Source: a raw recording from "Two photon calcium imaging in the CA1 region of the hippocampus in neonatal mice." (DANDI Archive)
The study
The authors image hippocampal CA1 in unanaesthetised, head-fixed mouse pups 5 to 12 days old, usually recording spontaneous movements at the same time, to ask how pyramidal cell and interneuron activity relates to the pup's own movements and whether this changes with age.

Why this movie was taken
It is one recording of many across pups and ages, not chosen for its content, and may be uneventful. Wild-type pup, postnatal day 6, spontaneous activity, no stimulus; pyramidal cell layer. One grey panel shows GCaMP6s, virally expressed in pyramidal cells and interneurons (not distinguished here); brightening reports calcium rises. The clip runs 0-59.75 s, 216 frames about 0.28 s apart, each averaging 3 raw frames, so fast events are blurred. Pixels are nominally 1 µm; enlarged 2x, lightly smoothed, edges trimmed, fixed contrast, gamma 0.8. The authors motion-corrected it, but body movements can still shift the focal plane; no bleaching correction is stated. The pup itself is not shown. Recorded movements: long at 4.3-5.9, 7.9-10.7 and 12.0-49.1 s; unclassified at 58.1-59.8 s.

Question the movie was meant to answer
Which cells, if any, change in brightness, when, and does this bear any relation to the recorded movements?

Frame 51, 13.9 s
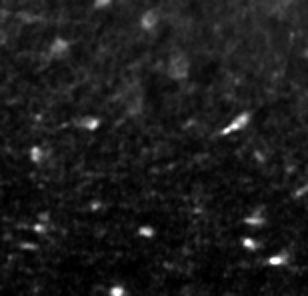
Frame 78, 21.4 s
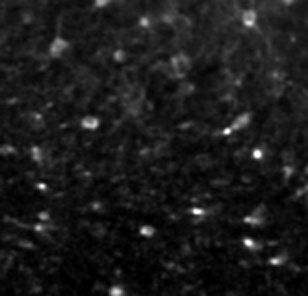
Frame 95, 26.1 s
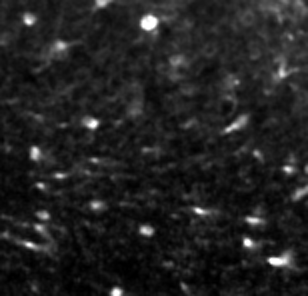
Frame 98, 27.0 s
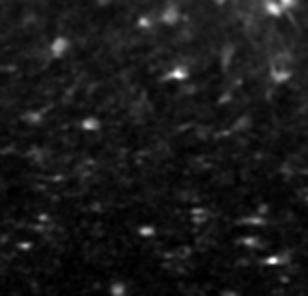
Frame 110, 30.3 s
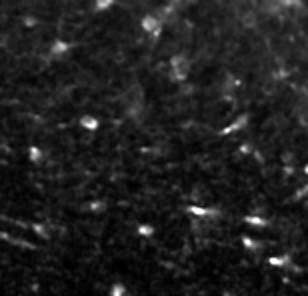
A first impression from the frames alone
Population response does not scale with movement duration: 37 s of long movement draws no field-wide burst, yet one unclassified movement is followed by about a hundred sites. Seen: the long movement brings fifteen to twenty sustained cells plus scattered singles, whereas the burst recruits roughly a hundred sites within about half a second of 58.8 s. Established knowledge: in infant rodents, sensory feedback from sleep twitches often drives forebrain activity strongly, while feedback from wake movements can be gated. Inference: the long movement may be wake-like with gated feedback or strong inhibition, and the last movement may follow a return toward sleep during the nine-second pause. Behavioural state and movement type are not known here. The last movement may continue past the clip, so its length cannot be used.

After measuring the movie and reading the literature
Burst at last movement; long-movement comparison undecided
In a six-day-old mouse pup, one short final movement coincided with a field-wide burst in the hippocampus and one 37-second movement showed no burst of that size, but sleep state was not recorded, the image partly lost focus during the long movement, and in sister recordings such bursts often began without a recorded movement starting just before.

What cannot be tested comes first: no EMG or video accompanies the clip, so whether the pup was asleep or awake, and hence gating, is undecided.

The last movement does coincide with a genuine network burst. From 58.1 to 59.5 s brightness roughly doubles and active sites climb from 29 to 111. Ring-shaped cell bodies light up over about a second while the bright landmark at the bottom stays. Activity had already grown to about 30 sites before the movement.

The 37-second movement showed no burst of that size: pasting the real burst into each of 131 windows would have exceeded everything seen there in 131 of 131, even dimmed by the measured loss of focus. A half-size burst is excluded only in the 71 of 71 in-focus windows; dimmed and blurred, it would have stood out in just 53 of 131. The bottom landmark falls to a fifth of its resting brightness and recovers repeatedly, and the texture leaves and partly regains its resting pattern. Loss of other landmarks, which I first took as focus evidence, also happens during sister-movie bursts, so it is not specific. Focus is not the whole answer: at 12-14 s the spot is undimmed and there is no burst. Nor is the long movement quiet, with a median of 37-42 sites above the quiet baseline.

Across six movies, activity rose through half of each movie's maximum within 2 s of onset for 0 of 5 long movements, 1 of 5 unclassified (this burst), 2 of 5 complex, 2 of 7 startles and 2 of 25 twitches. The long count favours the first reader, although three of the five are in this clip; the unclassified, twitch and complex counts do not. Of 20 runs of high activity, 14 had no labelled movement onset in the 2 s before. In the same pup's other recording the largest burst, 185 sites, preceded the movement it overlapped. The 179-site burst of another pup also began before its complex movement.

The source paper reports population bursts alternating with low activity at P5-6, 16% 'inhibiting' movements at P6, and no significant twitch-complex difference overall, with a smaller wake response in one P5 pup. Wake gating is known in rat cuneate and cortex; stimulation under anaesthesia evokes early sharp waves in about a third of trials. Only this single instance is left as new.

I favour, at about 65%, ordinary variability in loosely movement-linked early bursts, seen through an unstable plane. This is inferred from few events, in excerpts of one minute; gating is neither shown nor excluded.

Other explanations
(1) Wake-like gating or smaller wake response in the long movement, release after the pause. For: 0 of 5 long onsets reach half-maximum; the paper's one P5 EMG pup responded less to wake than REM movements; cuneate/cortical gating in P8-10 rats. Against: state unknown; the paper finds no significant twitch/complex difference overall; twitches reach half-maximum in only 2 of 25 here; 724 has 158 sites just after a complex onset at 40.8 s, though a twitch at 40.2 s precedes it; in 731 the 179-site burst crosses half-maximum at 1.4 s, before its complex movement at 1.9 s, and 120 sites follow the one at 42.5 s. About 0.17.
(2) Focus loss alone hid a burst. For: spot dimming; a dimmed, blurred half-size burst would be missed in 78 of 131 windows. Against: a full-size burst dimmed as measured would be seen in 131/131; no burst at in-focus 12-14 s. About 0.12.
(3) Terminal burst is a plane shift. For: texture correlation falls to 0.55. Against: spot kept (66-74 against 73.6), many separate ring somata rise over several frames. About 0.03.
(4) Strong inhibition: untested; the paper finds somatic inhibition immature at this age. About 0.03.

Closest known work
Nearest: PMC9363116 (opened): same dataset, movement-linked bursts, explicit twitch/complex and REM/wake comparison over many movements; it does not, in the parts read, analyse duration or focal displacement. Left as new: only one un-averaged instance (one burst, one long movement without one), no new principle. PMC4995095 (opened passages): sleep twitches, not wake movements, drive P8-10 rat sensorimotor cortex through cuneate gating; different region, species, method. PMC10217913 (opened passages): P5-6 rat, somatosensory stimulation evokes hippocampal eSPWs in about 33% of trials; urethane, electrophysiology. PMC7318612 (opened passages): locomotion-related z shifts make spurious two-photon signals in mouse cortex; not neonatal CA1. PMC11489827 (opened passages): neonatal CA1 synchrony, in vitro z-drift periods excluded; not movement. PMC6320070, PMC11082381: abstracts only.

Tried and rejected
Lateral registration: shifts <=0.4 px while texture changed, so it does not rule out axial motion. Spot maximum saturated, so summed area used; saturation makes dimming an underestimate. Landmark loss withdrawn as specific focus evidence, since it also accompanies bursts in sisters. Half-size exclusion over the whole movement withdrawn: holds for 71/71 in-focus windows only. Whole-movie baseline undercounts long-movement sites; recounted on quiet frames. Cumulative counts noisy. Prominence-based burst onsets missed the terminal burst and gave early onsets; replaced by half-maximum runs. Half-maximum is relative to each movie's own peak. Response against preceding quiet not fitted: too few, mixed events. EMG/state test cannot be run.
Averaging and excerpting: averaging three raw frames blurs onsets by about 0.28 s but cannot create or hide a second-long burst; one imaging plane can hide cells; the clip ends 1.7 s into the last movement, so its length and the burst's decay are unknown, and one-minute excerpts make the movement counts small and unrepresentative. Fixed contrast clips the brightest pixels.

